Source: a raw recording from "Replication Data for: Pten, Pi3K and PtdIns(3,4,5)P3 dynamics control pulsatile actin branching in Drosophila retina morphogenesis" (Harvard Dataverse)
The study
The authors film living Drosophila retinas (pupal, inferred; exact age not recorded), mostly once a minute for about an hour, comparing wild-type eyes with eyes altered in Pten, Pi3K or Rac, using reporters of junctions, F-actin, myosin II, PIP3 and other proteins. General knowledge: Pi3K makes the membrane lipid PIP3 and Pten removes it; each ommatidium shows four cone cells inside two primary pigment cells, surrounded by lattice cells and bristles.

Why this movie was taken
It is one of three recordings of the PIP3 sensor in pten3 mutant eyes (EGUF method), collected alongside wild-type and other genotypes for comparison. Single face-on confocal view; grey is tGPH, a GFP-tagged PH domain that binds PIP3 (channel inferred from file name and pattern). 60 frames 60.1 s apart, 0 to 59.1 min; 0.120 µm per pixel before downscaling. No stimulus is recorded. Stacks were z-aligned, smoothed, projected and drift-corrected; black margins are padding. The eye is curved and the slab thin, so dark regions, changes in visible area or fading may reflect focus drift or bleaching.

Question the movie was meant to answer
In an eye mutant for pten, where is the PIP3 sensor found, and does its level at cell contacts change over time?

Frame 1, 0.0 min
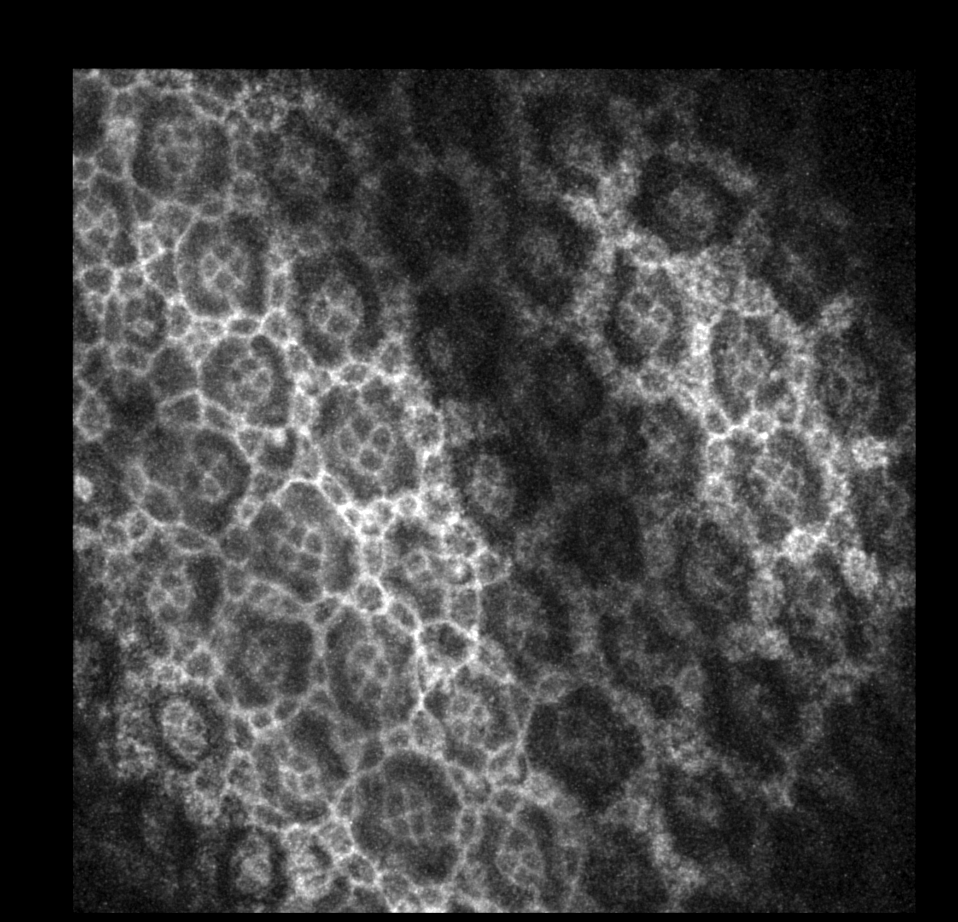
The pupal retina is an epithelium tiled with ommatidia, each with four cone cells inside two large primary pigment cells, while lattice cells and bristle groups fill the spaces between. In the fly retina, cells settle into this pattern as contacts shrink and lengthen under actomyosin tension and actin-driven expansion. Pi3K makes PIP3 in the plasma membrane and Pten removes it, so the two together set how much PIP3 each contact carries. Here the EGUF method makes essentially the whole eye pten mutant, and tGPH moves from cytoplasm to membrane where PIP3 is present. The movie therefore asks where PIP3 sits without this brake, and whether contacts still vary it.

At the start, tGPH outlines most in-focus cells, strongest along contacts among lattice cells and between lattice and primary cells, and thinner between cone cells. PIP3 is therefore probably present around much of the cell perimeter, although crowded small cells pack more membrane into a small area, and unbound sensor adds cytoplasmic haze. Most ommatidia in focus have recognisable cone clusters, but the lattice is uneven, with small rounded cells bunched between some ommatidia. Whether PIP3 exceeds normal needs the wild-type recordings; the dark central band mostly reflects eye curvature.

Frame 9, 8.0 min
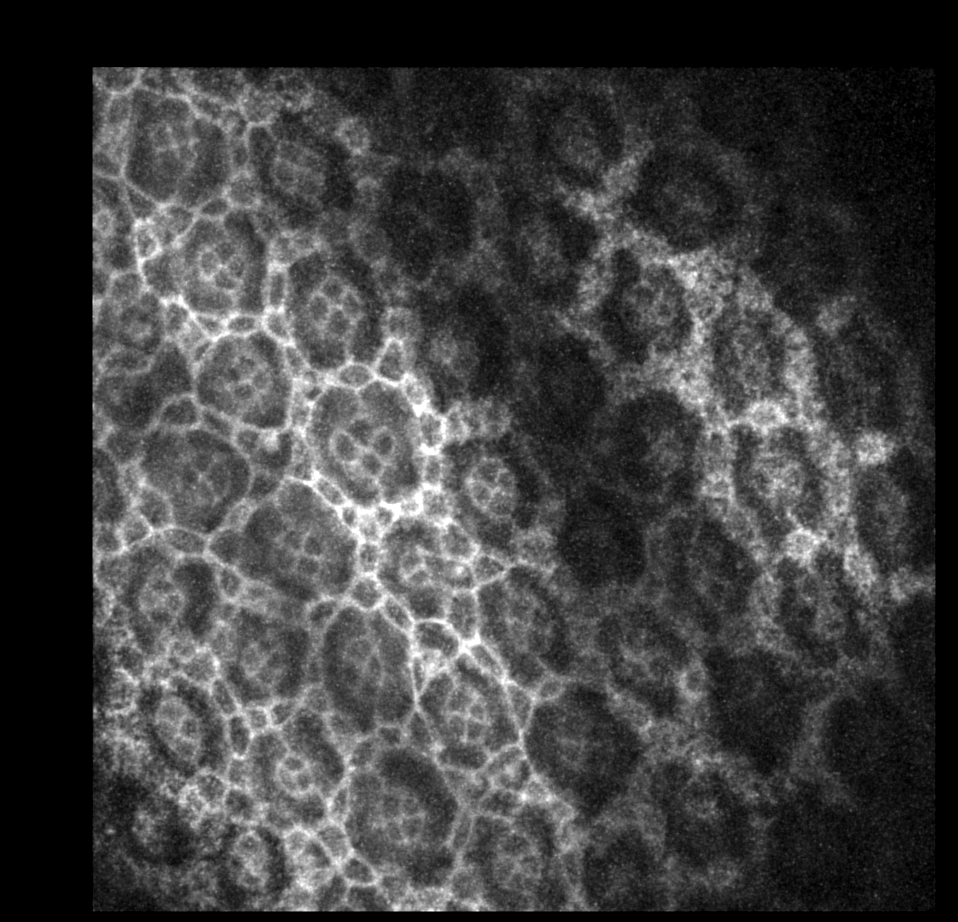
The lattice remodels at one place beside the dark central band, while most of the epithelium holds its arrangement. Two neighbouring lattice cells share a short contact at 0 min, about a quarter of an ommatidium's width; it shortens, and by about 5 to 7 min it has closed to a point where four cells meet: the two lattice cells, a small lattice cell and a primary pigment cell. This is how a neighbour exchange begins; in the fly notum, exchanges grow out of fluctuations in junction length that actomyosin helps set (PMC5703647). One of the cells also emerges from haze in these minutes, so a shifting section could exaggerate the change.

The shared point becomes a compact tGPH-rich corner. Four membranes crowd there, so this need not mean more PIP3 per unit membrane. tGPH marks nearly every other resolvable contact, suggesting that Pi3K keeps PIP3 there without Pten to remove it.

Contacts around several ommatidia beside the band gradually sharpen, including those between cone cells, while cone outlines blur across the band. Whole neighbourhoods change together and in opposite directions, which a shift in the section across the curved eye explains better than a coordinated rise and fall in PIP3.

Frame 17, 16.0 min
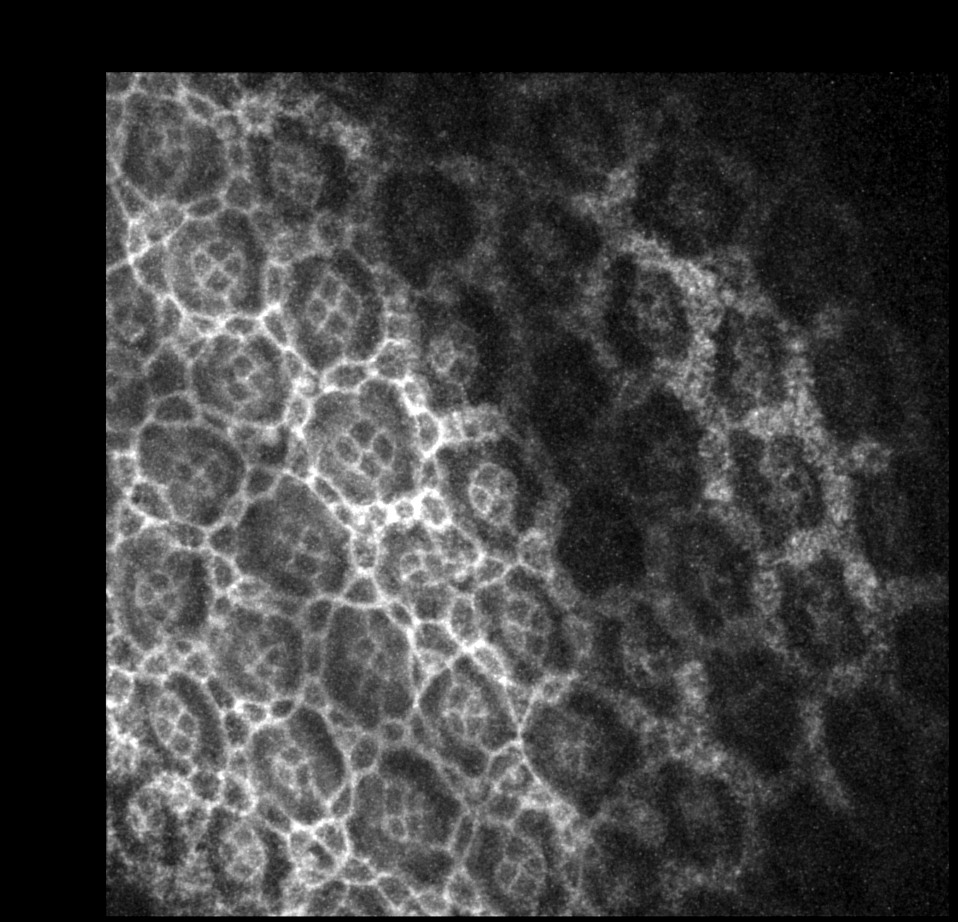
The lattice completes a neighbour exchange beside the dark band. From about 10 min the point where four cells met opens along a new line: a small lattice cell gains a contact with the primary pigment cell facing it, and the two lattice cells that touched at the start are now apart. The new contact reaches about a fifth of an ommatidium's width by 16 min. Losing Pten therefore does not prevent a contact from closing and another from growing, within about a quarter of an hour; cone cells in the fly eye take about 10 h to exchange neighbours (PMC8180261). The tGPH-rich corner draws out into this contact, which stays bright, so PIP3 is probably present on membrane that has only just met, although crowding adds to the signal.

Elsewhere PIP3 stays on nearly every contact in the well-resolved region. Without Pten, PIP3 can still be removed by other routes, such as 5-phosphatases, so a persistent outline probably reflects ongoing Pi3K synthesis rather than a static pool.

Across the band, small ring-like cells at lattice corners are brightest at about 9 to 11 min, then dim and blur by 13 to 16 min with the lattice around them. At the opposite edge, outlines emerge from haze. These opposite trends still favour a shifting section over PIP3 loss.

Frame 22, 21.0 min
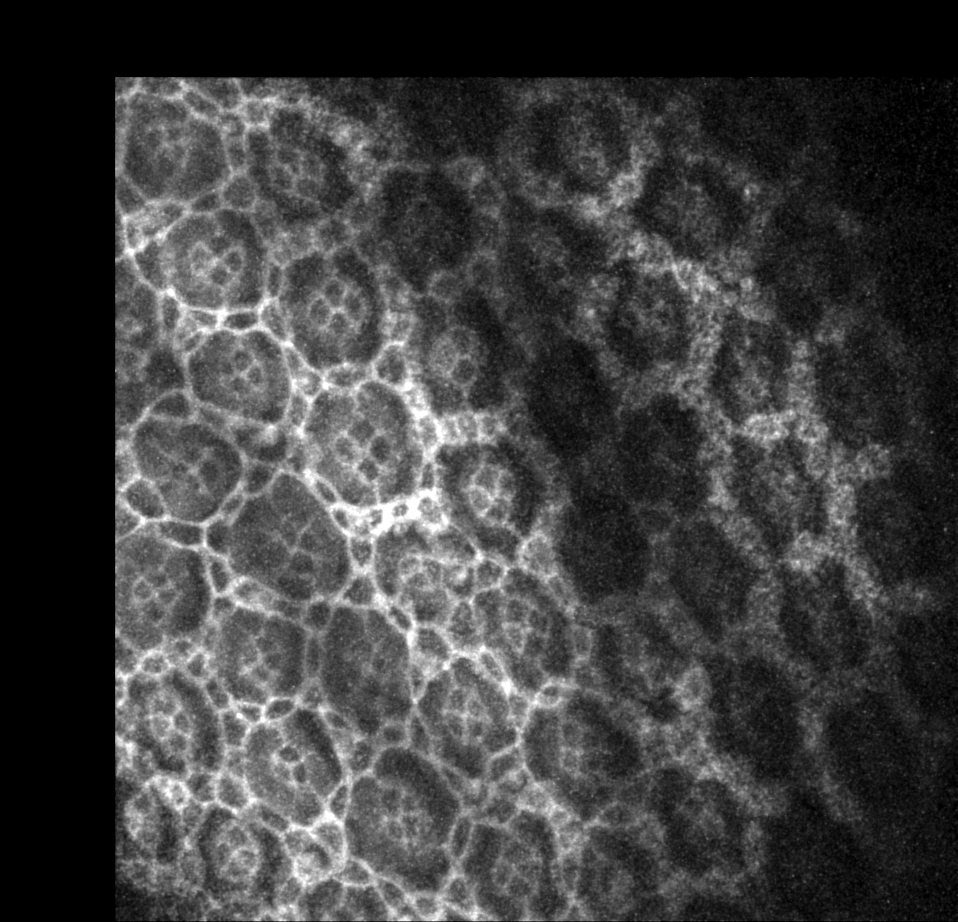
The lattice and cone cells keep PIP3 on nearly all resolvable contacts, and most ommatidia hold their shapes and neighbours. The contact made in the recent neighbour exchange lengthens a little more, to nearly a third of an ommatidium's width by 21 min, and the former partners stay apart, so the exchange is holding. Its tGPH signal eases as it lengthens, as expected if crowded membranes spread along it.

PIP3 is not evenly displayed: one row of very small lattice or bristle-group cells stays the most tGPH-rich spot from 16 to 21 min, as it has been since the first minutes. Such persistence differs from a brief pulse, but crowded membranes could produce it without more PIP3 per unit membrane. The gaps inside these cells look narrower at 21 min, too late and too slight to establish apical constriction.

In the large ommatidium beside this row, cone-cone contacts resolve into a clearer cross from about 18 min. Another ommatidium gains a sharply outlined, dark-centred cone profile by 19 to 21 min. Ommatidia at two far edges also emerge from haze, so a changing section probably explains much of this. A local PIP3 rise at cone contacts remains possible but unproven.

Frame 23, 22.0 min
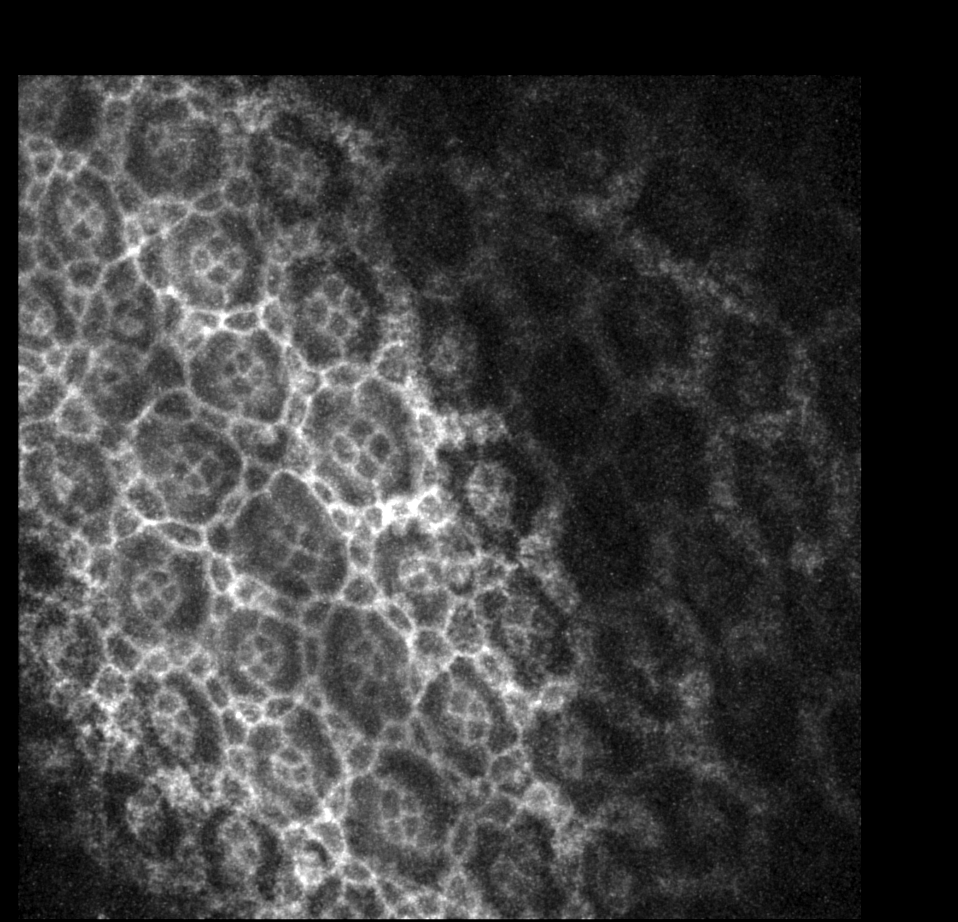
The lattice and cone cells show no real change in PIP3 over this minute. The microscope field has moved, bringing a strip of previously unseen epithelium into view, while the ommatidia followed so far keep their neighbours. In the new strip, tGPH again outlines lattice cells and several four-cone clusters, so PIP3 at most contacts extends across more of this pten mutant eye. Two ommatidia there lie close together, with few lattice cells clearly resolved between them. That could be irregular patterning or simply an oblique section.

Across the dark band, tGPH fades over whole neighbourhoods within one frame, and the cone cross beside the bright row blurs again. A change of section with the move explains this far better than synchronous PIP3 loss, so intensities before and after it should not be compared directly.

The row of small cells remains the most tGPH-rich, but some of its interiors now look rounder and more open, further weakening the suggestion of constriction at 21 min.

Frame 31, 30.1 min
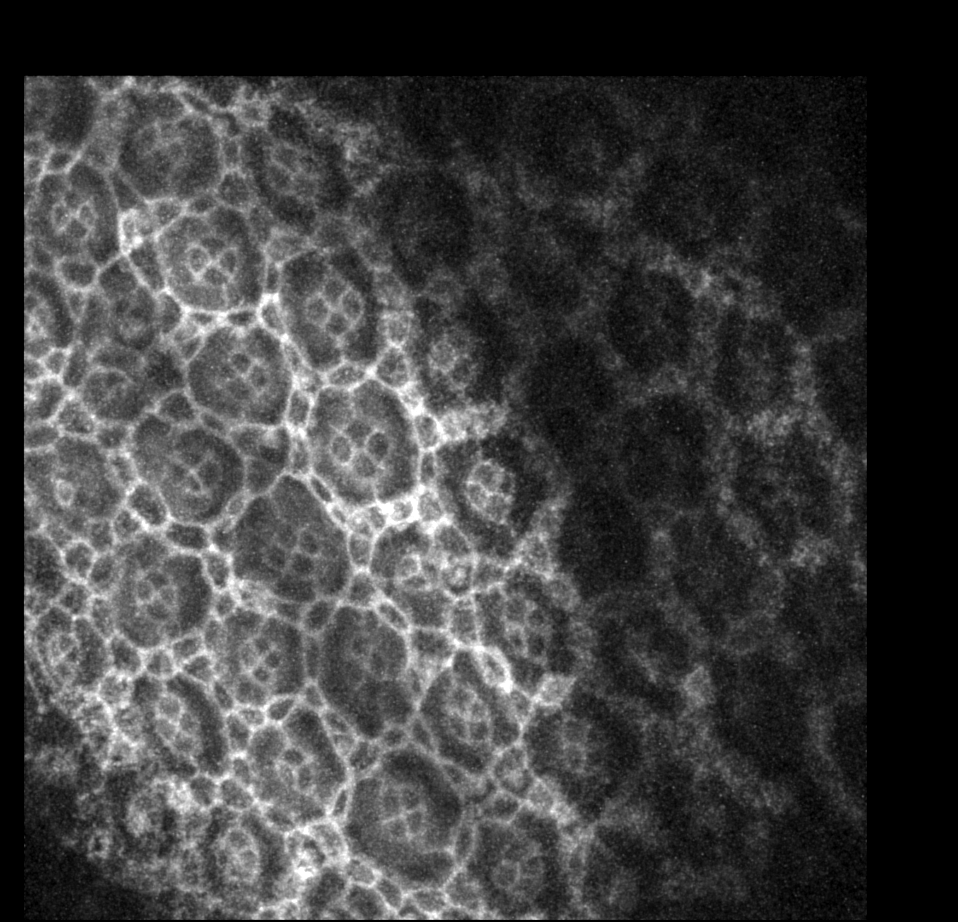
The lattice and cone cells keep PIP3 on nearly all resolvable contacts, and ommatidia mostly hold their neighbours, so eight more minutes without Pten bring no further large rearrangement. The clearest local change is in one small oval lattice cell near the dark band, one of the two that parted in the earlier neighbour exchange: its tGPH outline strengthens from about 26 to 27 min and forms a bright oval ring by 30 min, roughly 15% above its 25 min level. Contacts on its well-focused side do not change, but those on the side facing the band brighten by about a tenth as well. This is a better candidate for a local PIP3 rise than earlier ones, though the section reaching that flank must supply part of it, and a tilted or folded membrane could do the same.

Elsewhere, a bright lattice corner opens into a small outlined cell, and a lattice cell squeezed between two ommatidia looks flatter by 30 min. These may be slow apical area changes, but depth could contribute.

Cone outlines sharpen toward both edges of the visible epithelium, mainly by 30 min. A section reaching slightly deeper into the domed eye explains that better than a tissue-wide PIP3 increase.

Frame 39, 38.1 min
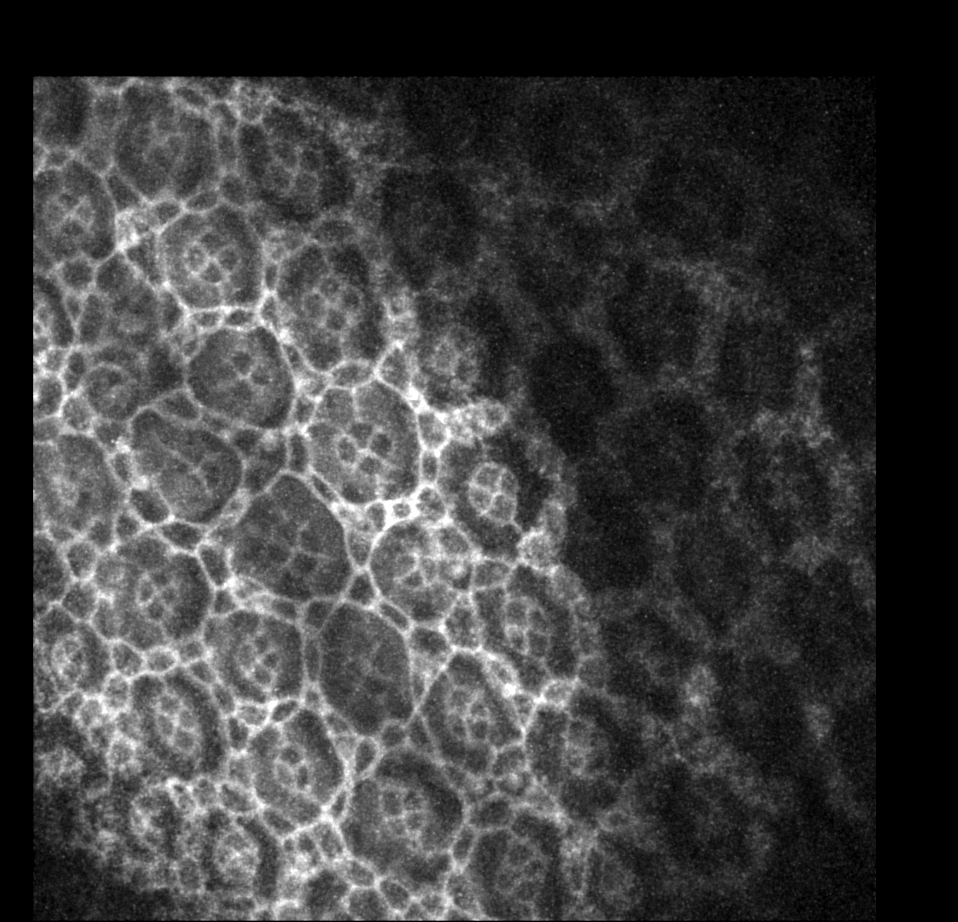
The small lattice or bristle-group cell near the dark band loses its tGPH-rich oval: the ring stays strong at 30 to 31 min, weakens unevenly, and by 37 to 38 min is patchier, while nearby contacts remain bright. With its earlier rise, this makes a roughly ten-minute local episode and the best candidate yet for a transient PIP3 change in a pten mutant contact. If real, it would mean Pi3K activity or other PIP3 removal still varies locally without Pten, though a membrane fold crossing the section could do the same.

Between two neighbouring ommatidia, narrow lattice cells look wider from about 34 min, perhaps apical relaxation, without obvious neighbour exchange.

Several ommatidia beside the band now show sharper cone crosses, and the thin contact between the two primary cells appears in some, indicating PIP3 there too. Other cone clusters blur meanwhile, so a shifting section explains this better than tissue-wide PIP3 change.

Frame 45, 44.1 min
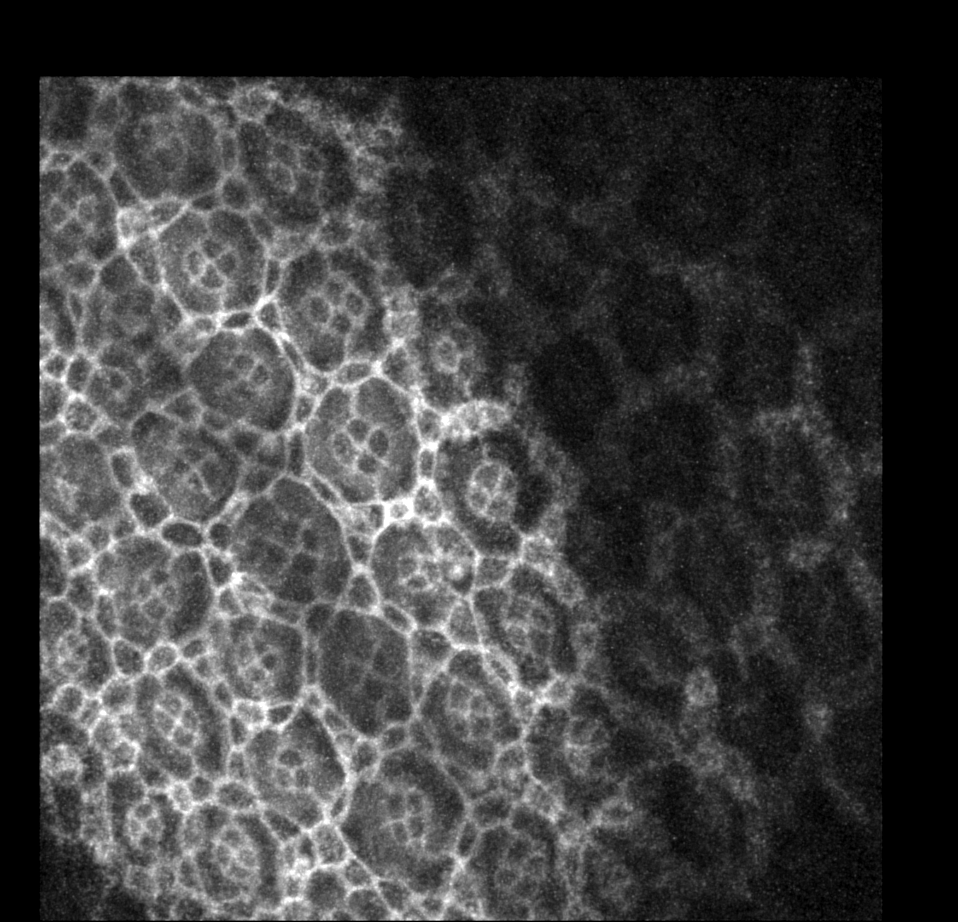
The lattice and cone cells keep their PIP3-bearing contacts through these six minutes, and most ommatidia hold their shapes and neighbours. The row of very small lattice or bristle-group cells stays among the most tGPH-rich sites, now almost half an hour after it was singled out. That supports a standing feature of these cells, either sustained PIP3 or densely packed membrane, rather than a pulse.

Cone contacts sharpen and blur from one minute to the next, including in the two large ommatidia with unusually dim interiors, so these flickers cannot be read as PIP3 cycles. At the outer edge opposite the dark band, by contrast, cone clusters and small lattice cells emerge steadily from granular haze, clearest at 43 to 44 min. The section has probably reached their junctions on the curved eye.

A small lattice cell near that edge looks rounder by 43 to 44 min, but its outline also varied earlier, so apical expansion is unproven. No contact clearly repeats the earlier ten-minute rise and fall.

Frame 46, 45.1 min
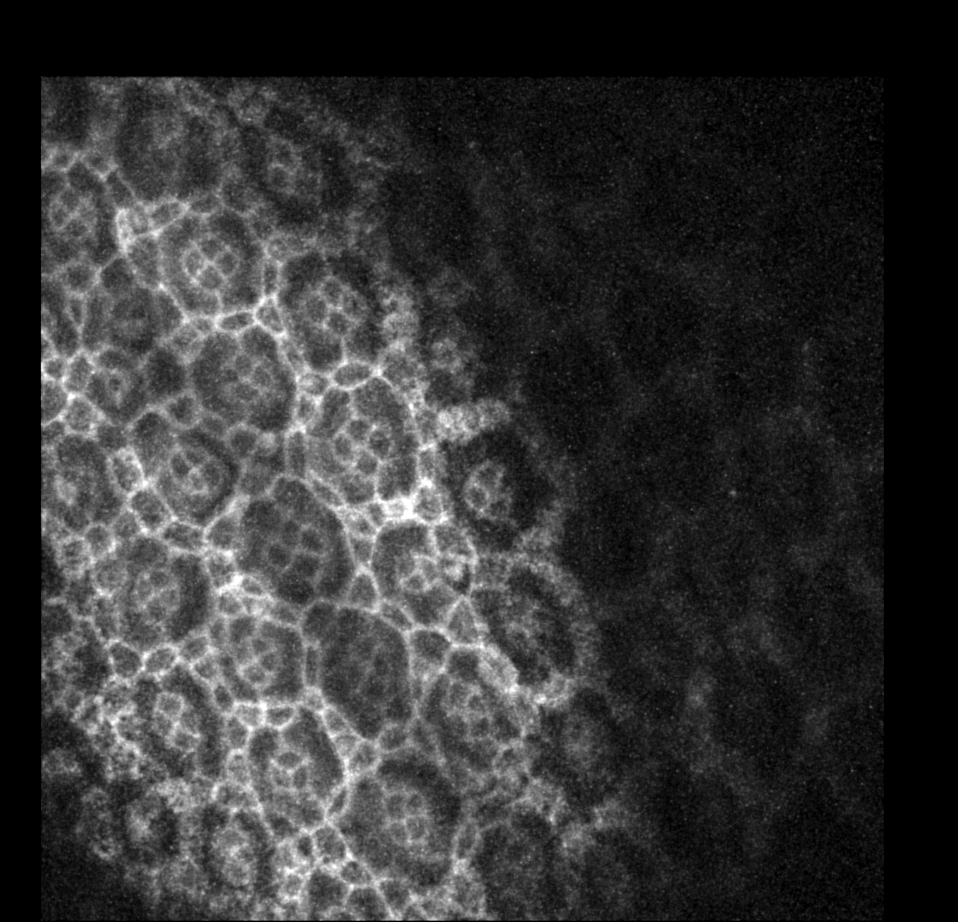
The lattice and cone cells show no convincing PIP3 change over this minute. What shifts is the level at which the epithelium is sampled. Along both borders of the visible region, contacts that were clean lines at 44.1 min break into granular haze together, while the central ommatidia keep their outlines and neighbours. Loss at both edges at once fits a section sitting slightly higher on the domed eye, closer to the cells' apical surfaces. Synchronous PIP3 removal would not be expected to spare the centre.

Several small lattice cells with dark interiors a minute ago now look more filled with tGPH, as expected if the section grazes their apical caps. The grainy texture may therefore be folded or microvillar apical membrane carrying PIP3, though cytoplasmic sensor and noise could contribute.

Of the two dim-centred ommatidia, one shows its cone cells more distinctly while its neighbour loses its cross, again without a shared PIP3 trend. The outer-edge clusters that emerged by 44 min have blurred again, supporting the focus explanation for their appearance.

